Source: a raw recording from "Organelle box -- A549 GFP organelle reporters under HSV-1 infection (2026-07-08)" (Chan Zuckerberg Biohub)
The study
Live A549 human lung adenocarcinoma cells, each well carrying one GFP-tagged organelle marker, are left uninfected or infected with mCherry-tagged herpes simplex virus 1 (HSV-1) at MOI 3 and imaged on a spinning-disk confocal.

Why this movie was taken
It is one of 32 infected fields (wells B2, C2) filmed with this marker, alongside 18 uninfected control fields (A2, D2); nobody chose it for what it shows. Four panels of one field: top left, GFP-TOMM20 (mitochondrial outer membrane), maximum projection that may not span the whole cell depth; top right, label-free phase, one plane; bottom left, the virus's mCherry, which fills infected cells, one plane; bottom right, Hoechst (DNA), one plane. Seven frames, at 0, 3, 6, 9, 12, 15 and 18 h after virus was added; 0.351 µm per pixel. Fluorescence is shown at gamma 0.7 with fixed contrast; the brightest parts can saturate. Bleaching, drift and focus are uncorrected. Cells can move, divide or detach unseen between frames, and fields of one well may overlap.

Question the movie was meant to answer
What, if anything, happens to the mitochondrial marker, cell shape, viral mCherry signal and nuclei over 18 h after HSV-1 is added?

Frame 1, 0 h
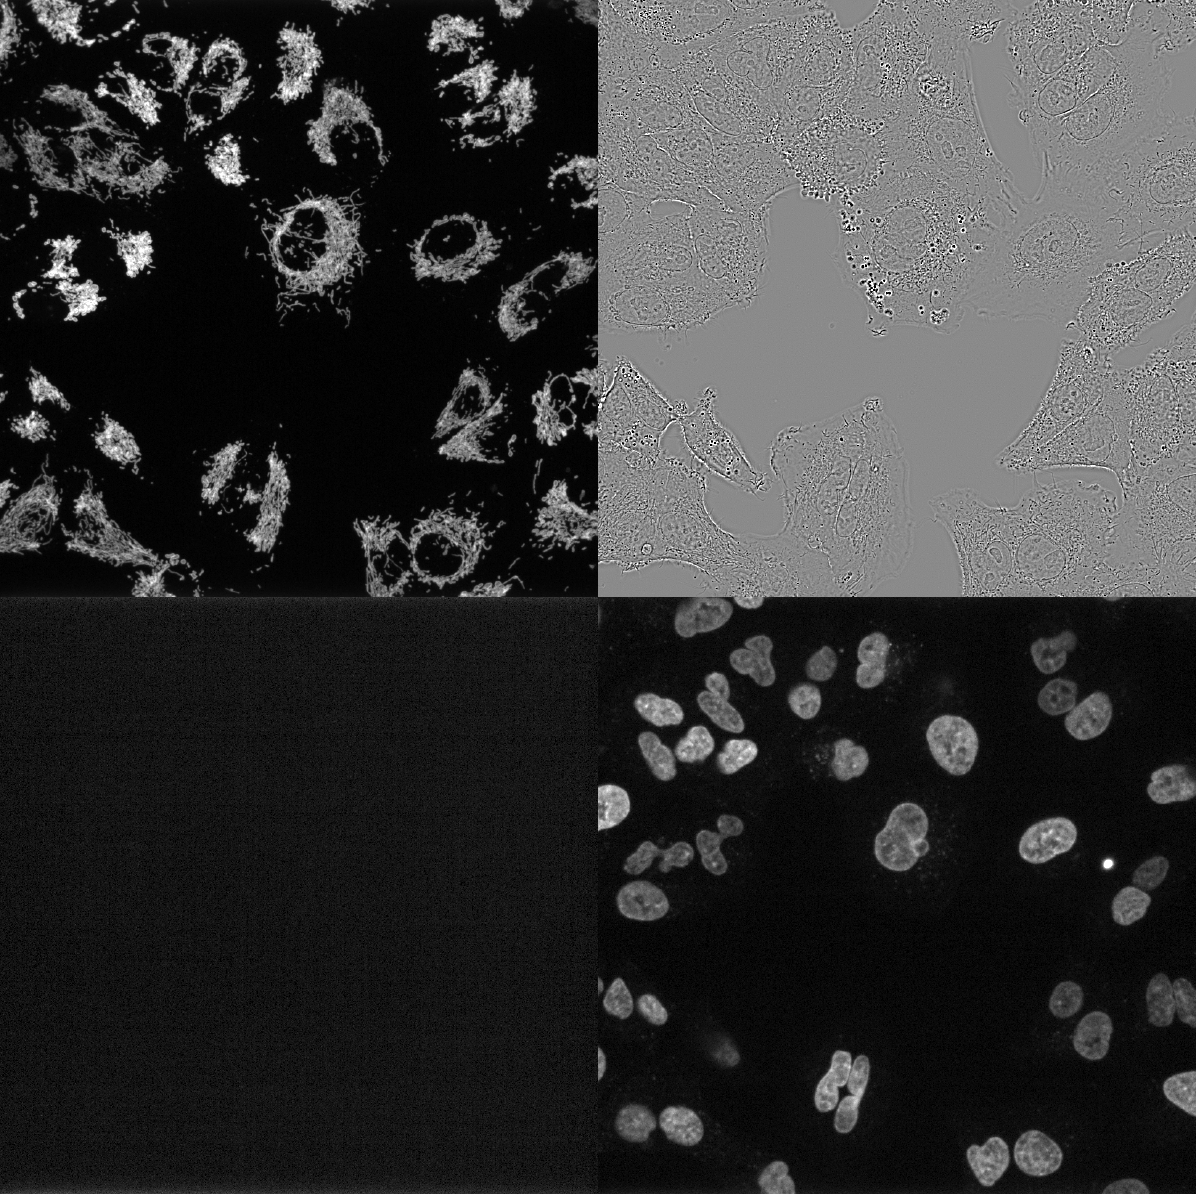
A549 cells, a lung adenocarcinoma line, are growing here as a flat, adherent sheet that has not closed over the substrate. TOMM20 is a receptor of the outer-membrane import complex, so its GFP tag outlines the mitochondria that fuse, divide and travel along microtubules. HSV-1 capsids ride the same tracks to the nuclear pores, where they release DNA for transcription and replication in the nucleus. The virus's mCherry must be made by the infected cell, so it will report viral gene expression rather than entry. At MOI 3 about 95% of cells should receive an infectious particle, if the titre holds for these cells.

At 0 h no cell shows mCherry above background, as expected before viral expression. The cells are well spread with thin lamellae, and their mitochondria are mostly short rods and tubules around the nucleus. Some cells hold them in dense clumps, while others extend looser networks outward. Most nuclei have textured chromatin, but several are already lobed or pinched, and two neighbouring cells near the central gap are loaded with refractile granules or vacuoles. These features precede any viral expression, so later lobing, clumping or vacuoles cannot by themselves be credited to HSV-1.

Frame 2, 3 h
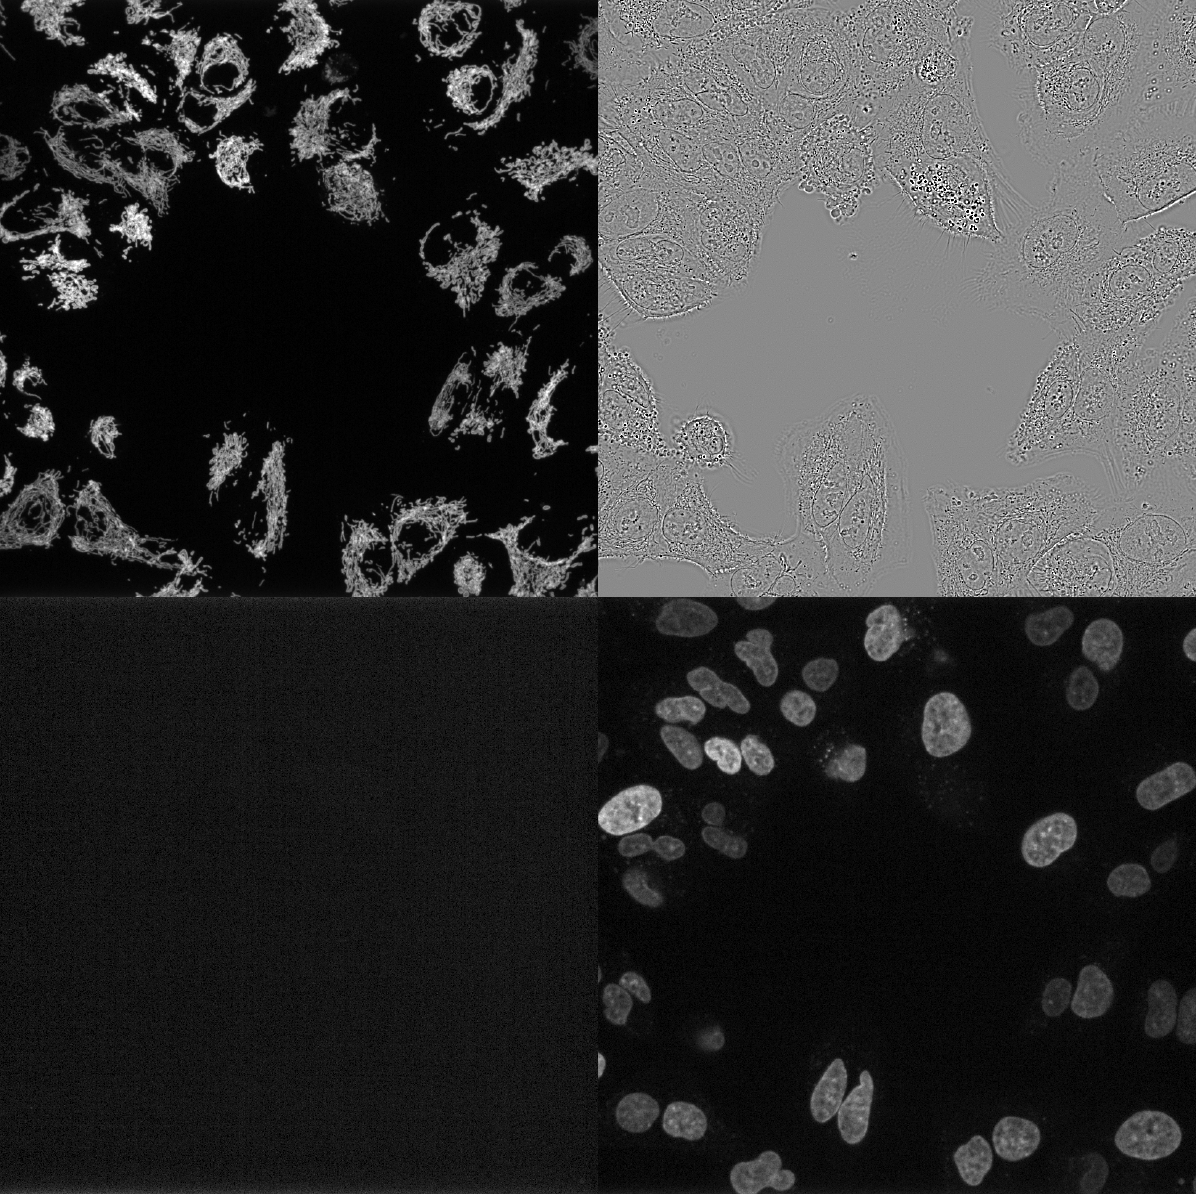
No cell yet makes detectable mCherry at 3 h. That does not rule out entry or immediate-early transcription, since the fluorophore must be translated, mature and accumulate. The sheet is nevertheless changing shape: the vacuole-loaded cell beside the central gap appears to have pulled back toward its neighbours, compacting its ring of mitochondria into a small tangle and enlarging the gap. Its large nucleus has vanished from the Hoechst plane, probably lifted out of focus as the cell thickened, though loss of the original cell cannot be excluded. Its granular neighbour has drawn in to a lobed edge, and a spread cell across the gap has rounded up on thin retraction fibres, without visibly condensed chromosomes. Three uninfected fields of this experiment instead spread further over the same three hours, so retraction here is probably a response to the inoculum or early infection, although a cell stressed beforehand could round up unaided.

Elsewhere mitochondria remain tubular, but one cell has shifted its ring to one side of the nucleus. Two pinched neighbouring nuclei now look smoother, so lobing here may be changeable, or depend on the focal plane.

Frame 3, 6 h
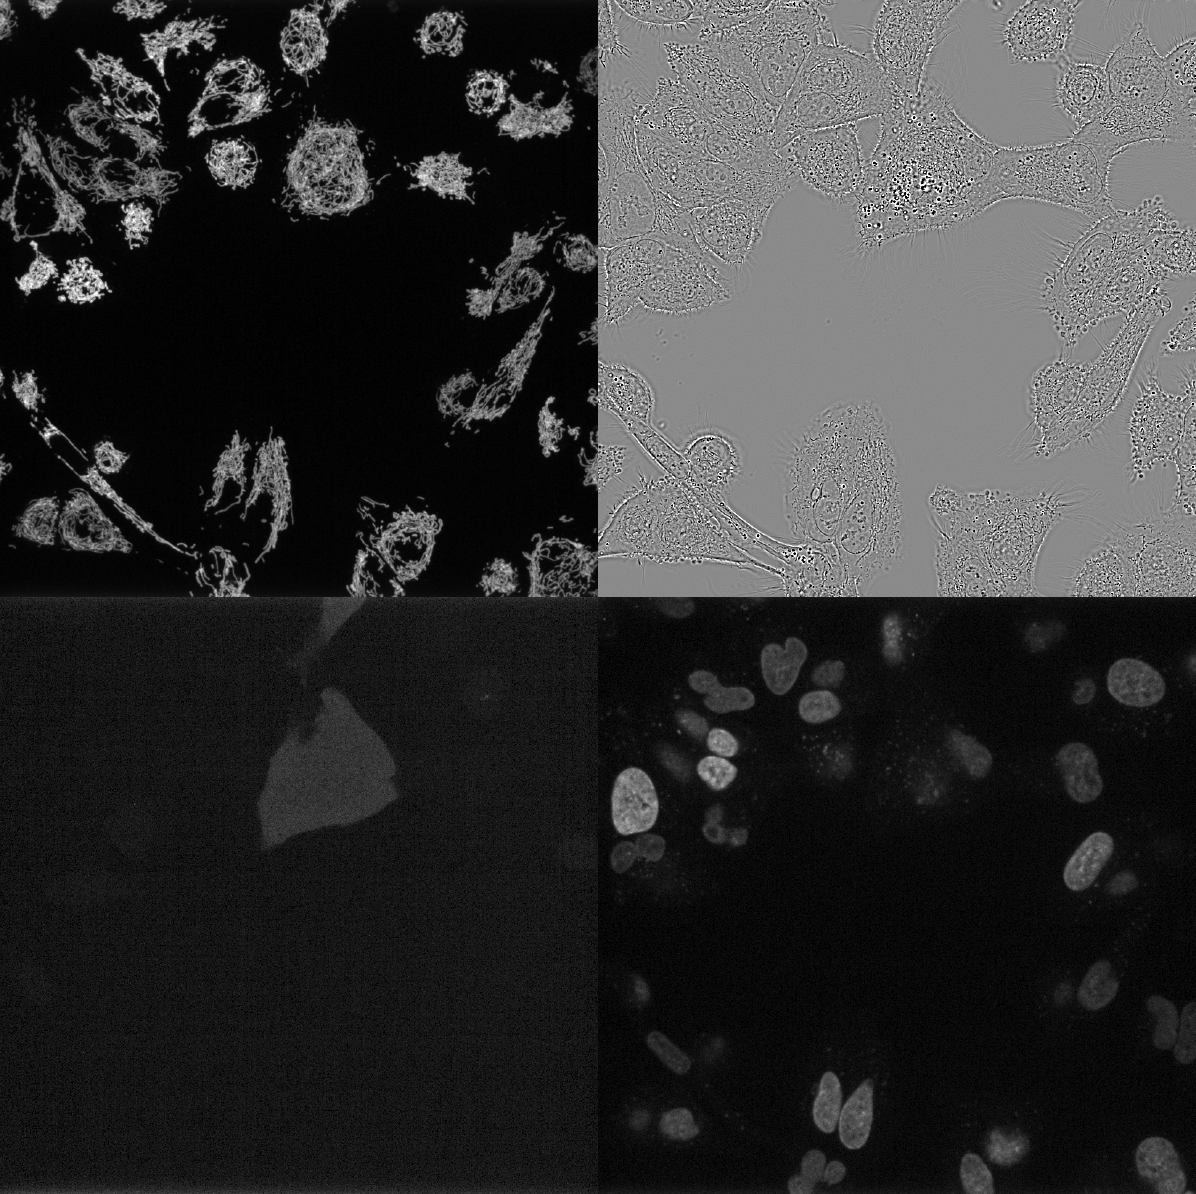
Viral gene expression has become detectable: the vacuole-loaded cell bordering the central gap and a cell above it now make similar, dim amounts of mCherry, a round cell near the upper right makes less, and a few others rise just above background. At a nominal MOI of 3 this is a staggered start; in other HSV-1 infections onset can vary by more than 3 h between cells under a common protocol (PMC5671993).

The vacuole-loaded cell's even mCherry outline now holds two nuclei, one blurred among the vacuoles and one at its edge, where at 3 h a boundary separated it from an upper neighbour with its own nucleus. One broad basket of long mitochondrial tubules replaces their two networks. The two cells have probably fused, although tight overlap would look similar.

Mitochondria have lengthened across the field, including in mCherry-negative cells such as the pair below the gap, whose short rods are now long tubules. Uninfected fields show no such lengthening, and other HSV-1 infections elongate mitochondria at 4–12 h (PMC11045090), so this is probably an early response to infection or to infected neighbours.

Cells are also pulling in on retraction fibres and opening gaps while uninfected sheets keep closing theirs, so the retraction accompanies infection although most of these cells lack mCherry.

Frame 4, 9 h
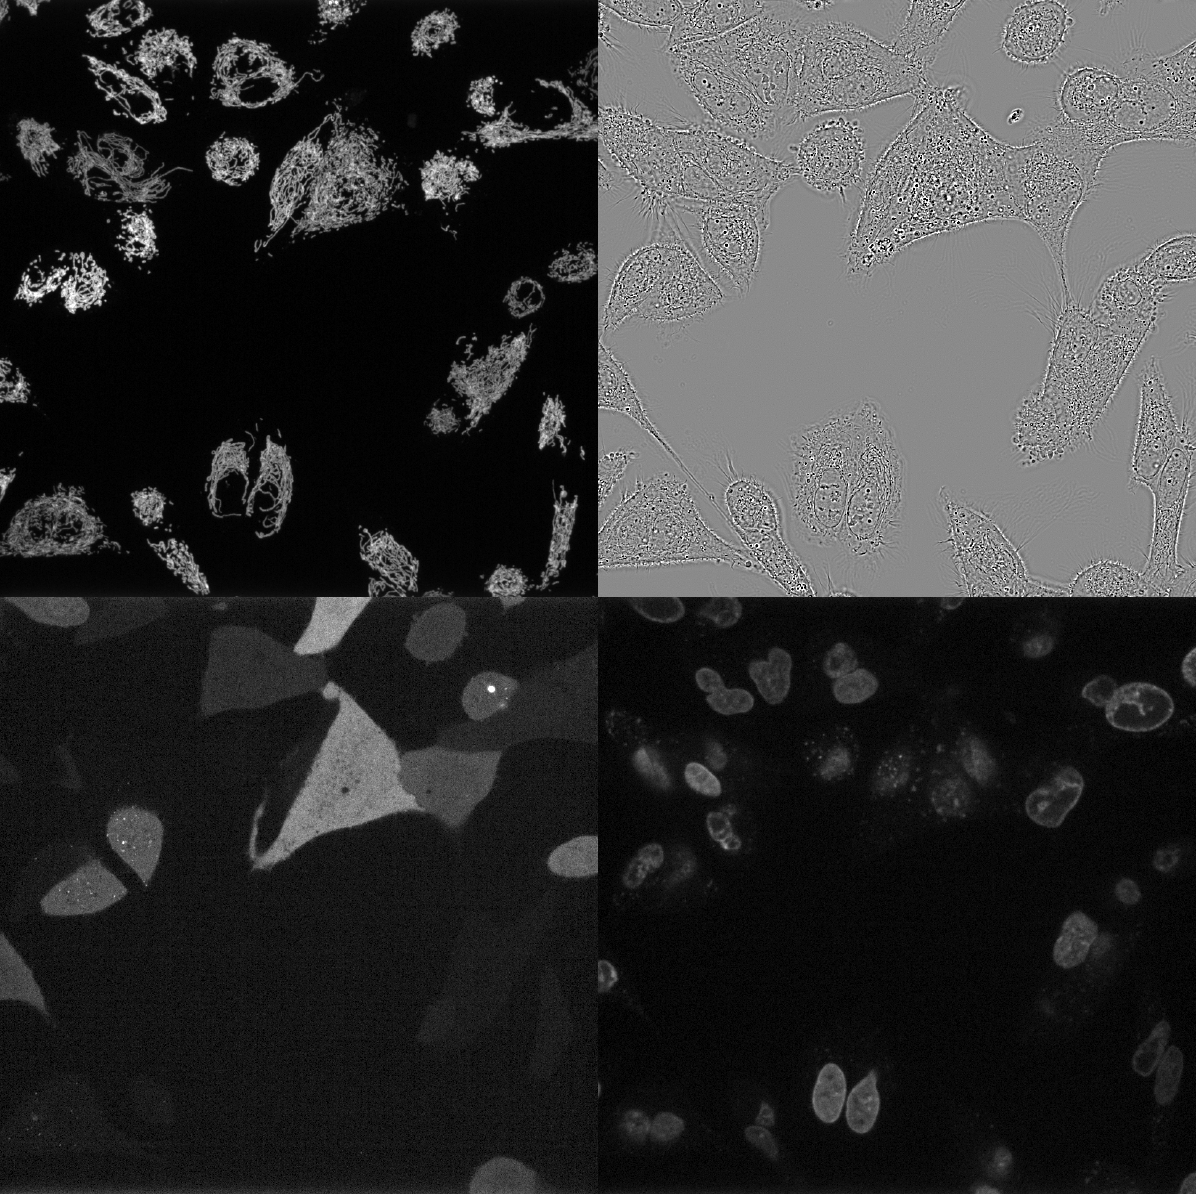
Infection now reaches the nuclei of several cells. Their DNA has moved into a bright rim around a darker interior, with curved strands remaining inside, as in the large oval nucleus near the upper edge, the vacuole-loaded cell's right-hand neighbour and a small lobed nucleus left of the gap, all in mCherry-positive cells. In other HSV-1 infections, growing viral replication compartments push host chromatin to the nuclear edge (PMC6832731), so that is the likely cause, although viral DNA itself is not marked here. The mCherry-negative pair below the gap keeps more evenly filled nuclei.

About half of the nuclei in view now lie in clearly mCherry-positive cells, at very different levels, while the first two expressers have brightened strongly. This supports the staggered start; most late starters probably carry input virus, since progeny would have had little time to reach new cells and express. Bright mCherry puncta in some cells could be aggregates or lysosomal deposits.

Mitochondria remain long and tubular in many cells, even some with marginated chromatin, and the mCherry-negative pair now carries its longest, least interrupted tubules so far. The mitochondria of the vacuole-loaded, two-nucleus body have become a denser, fan-shaped mass beside the network of a slender, nearly mCherry-negative cell that has pressed alongside, so overlap complicates its reading. Most positive cells stay attached and spread.

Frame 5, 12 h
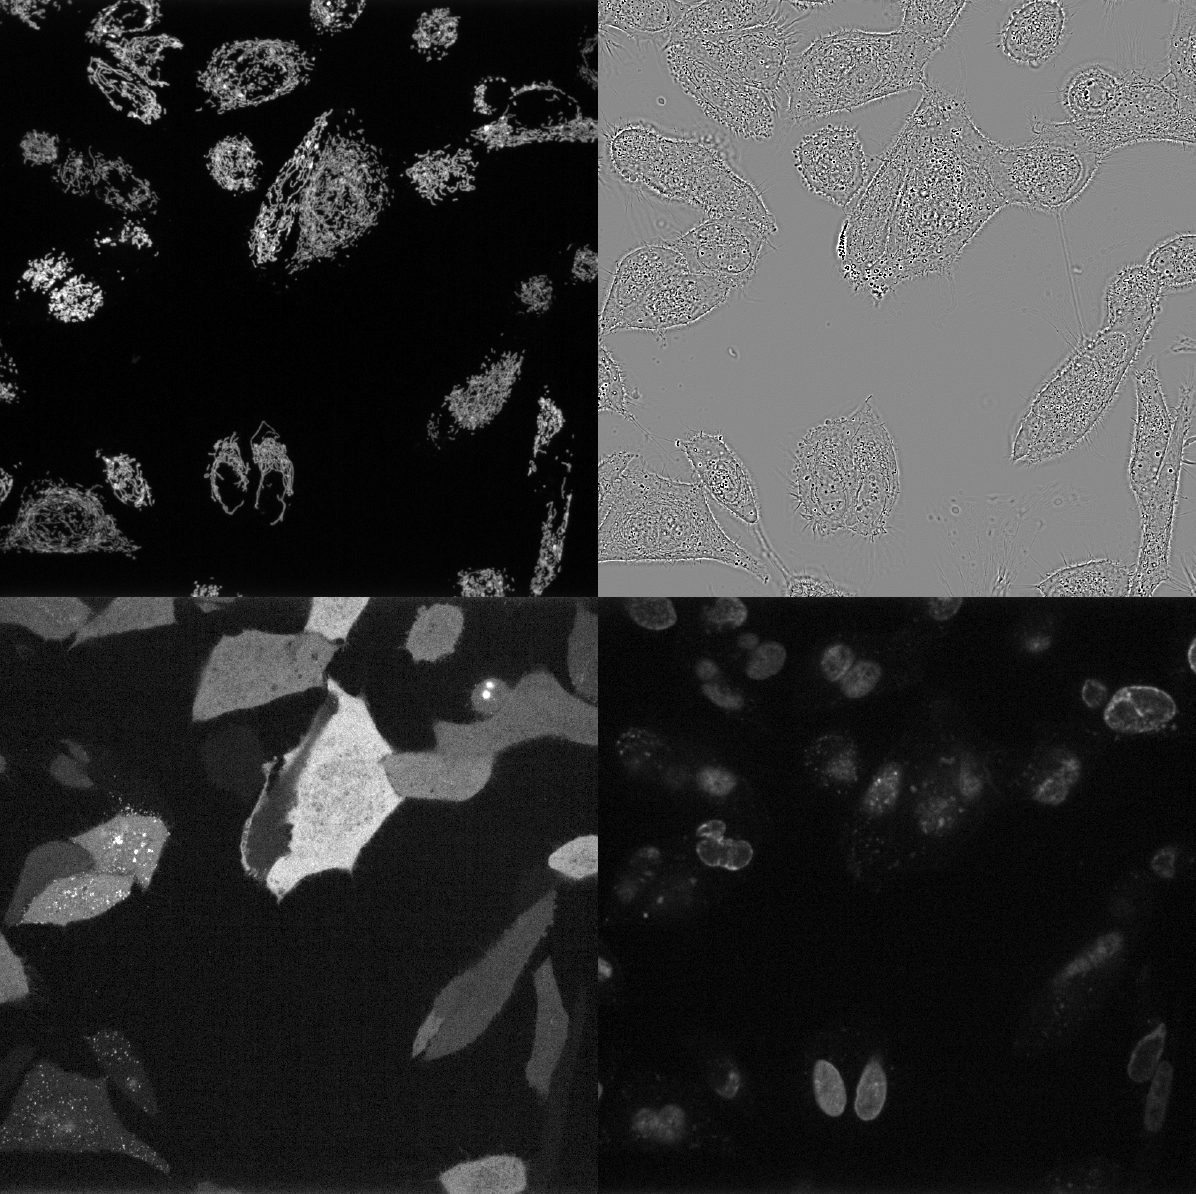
Viral expression has spread to most cells, and mitochondria are now breaking up in some of them. In the adjoining mCherry-positive cells left of the gap, TOMM20 has gone from dense tubule clumps to separate short pieces. The elongated cell across the gap, now clearly mCherry-positive, and the vacuole-loaded cell also carry mostly short elements. The pair below the gap and another pair in the upper left are both mCherry-negative and keep long tubules and evenly filled nuclei, so loss of the long tubules broadly follows infection, probably through more fission or less fusion. Yet the left cells are dimmer than the vacuole-loaded cell but more fragmented, with more mCherry puncta, so reporter level alone does not predict damage; stress could contribute.

Chromatin stays marginated in the lobed nucleus of the left group and the large oval nucleus, and a slim nucleus at the right edge is now clearly rimmed, consistent with growing replication compartments.

The vacuole-loaded cell's right-hand neighbour has withdrawn its long process, leaving a thin thread. One mCherry-negative cell near the lower edge is gone, leaving fibres and debris; it either migrated away or detached.

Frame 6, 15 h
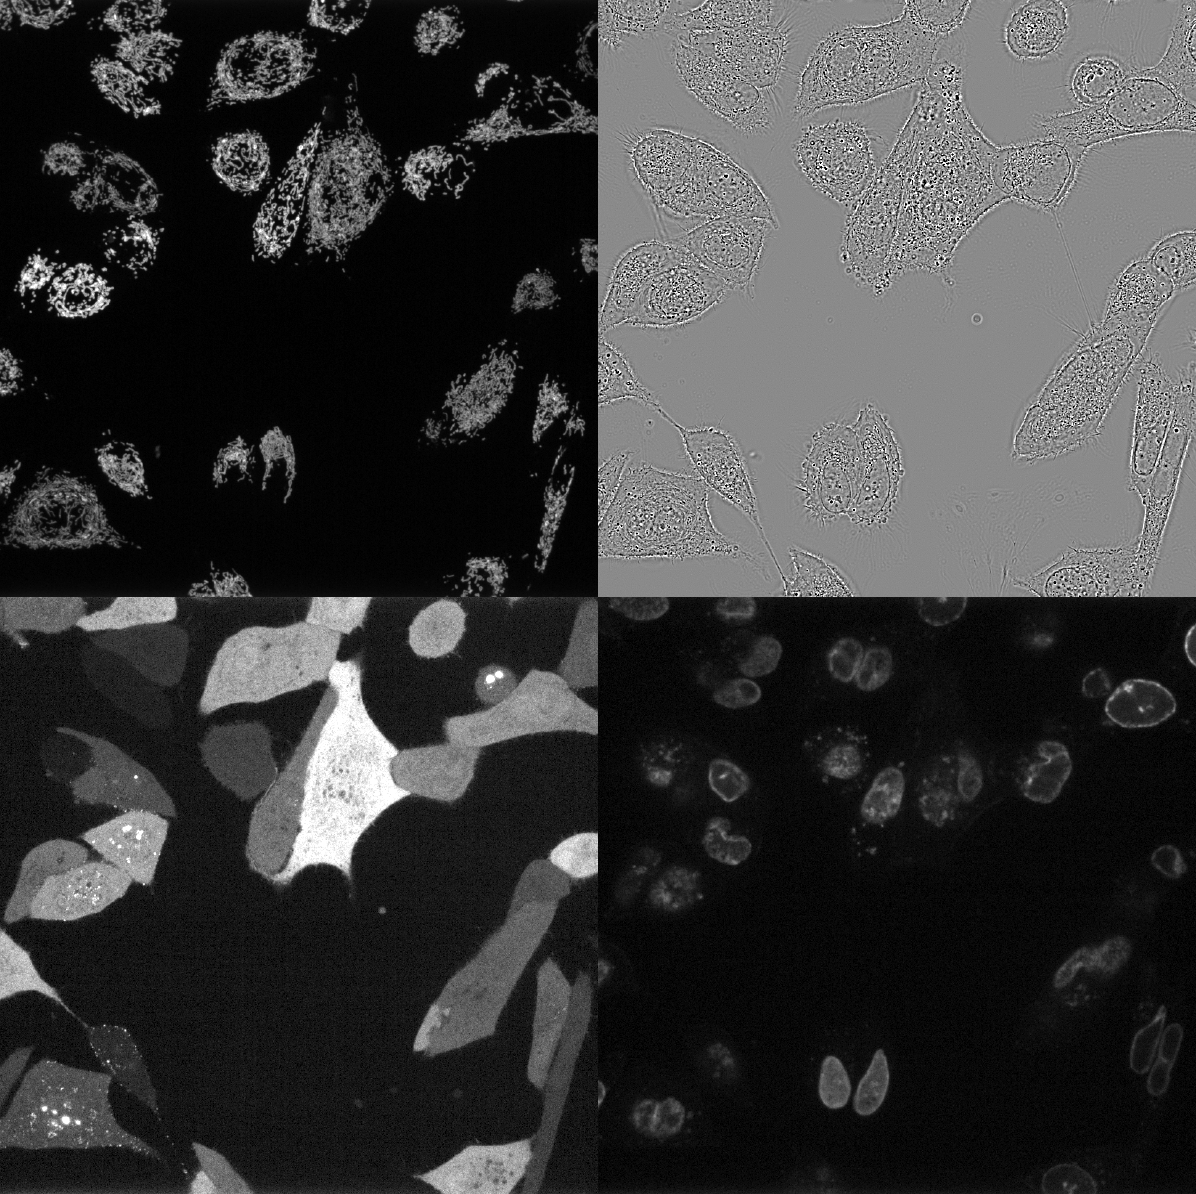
Late-starting cells are now catching up, so nearly every cell makes mCherry, and their mitochondria break up as they do. The slender cell pressed against the vacuole-loaded cell has gone from faintly to clearly positive, and its tubules, long at 9 h and partly broken at 12 h, are now short pieces. The upper-left pair has risen from background to faint mCherry and lost its long tubules over the same interval. This strengthens the link to infection and suggests fragmentation can accompany early expression, probably through altered fission and fusion.

The pair below the gap is a caution: still mCherry-negative with evenly filled nuclei, its cells have drawn their mitochondria into smaller clumps, about a third less in projected area than at 12 h, shorter in one cell. Stress, signals from infected neighbours or undetected infection could explain that.

Chromatin margination has spread to a round nucleus in the left group, the two nuclei of the cell above the vacuole-loaded one and nuclei at the upper and lower edges, while the large oval nucleus has lost most internal strands, consistent with expanding replication compartments. In the lower-left cell, fine mCherry puncta have given way to fewer, larger deposits, perhaps coalescing aggregates or lysosomes. Most cells remain attached and spread.

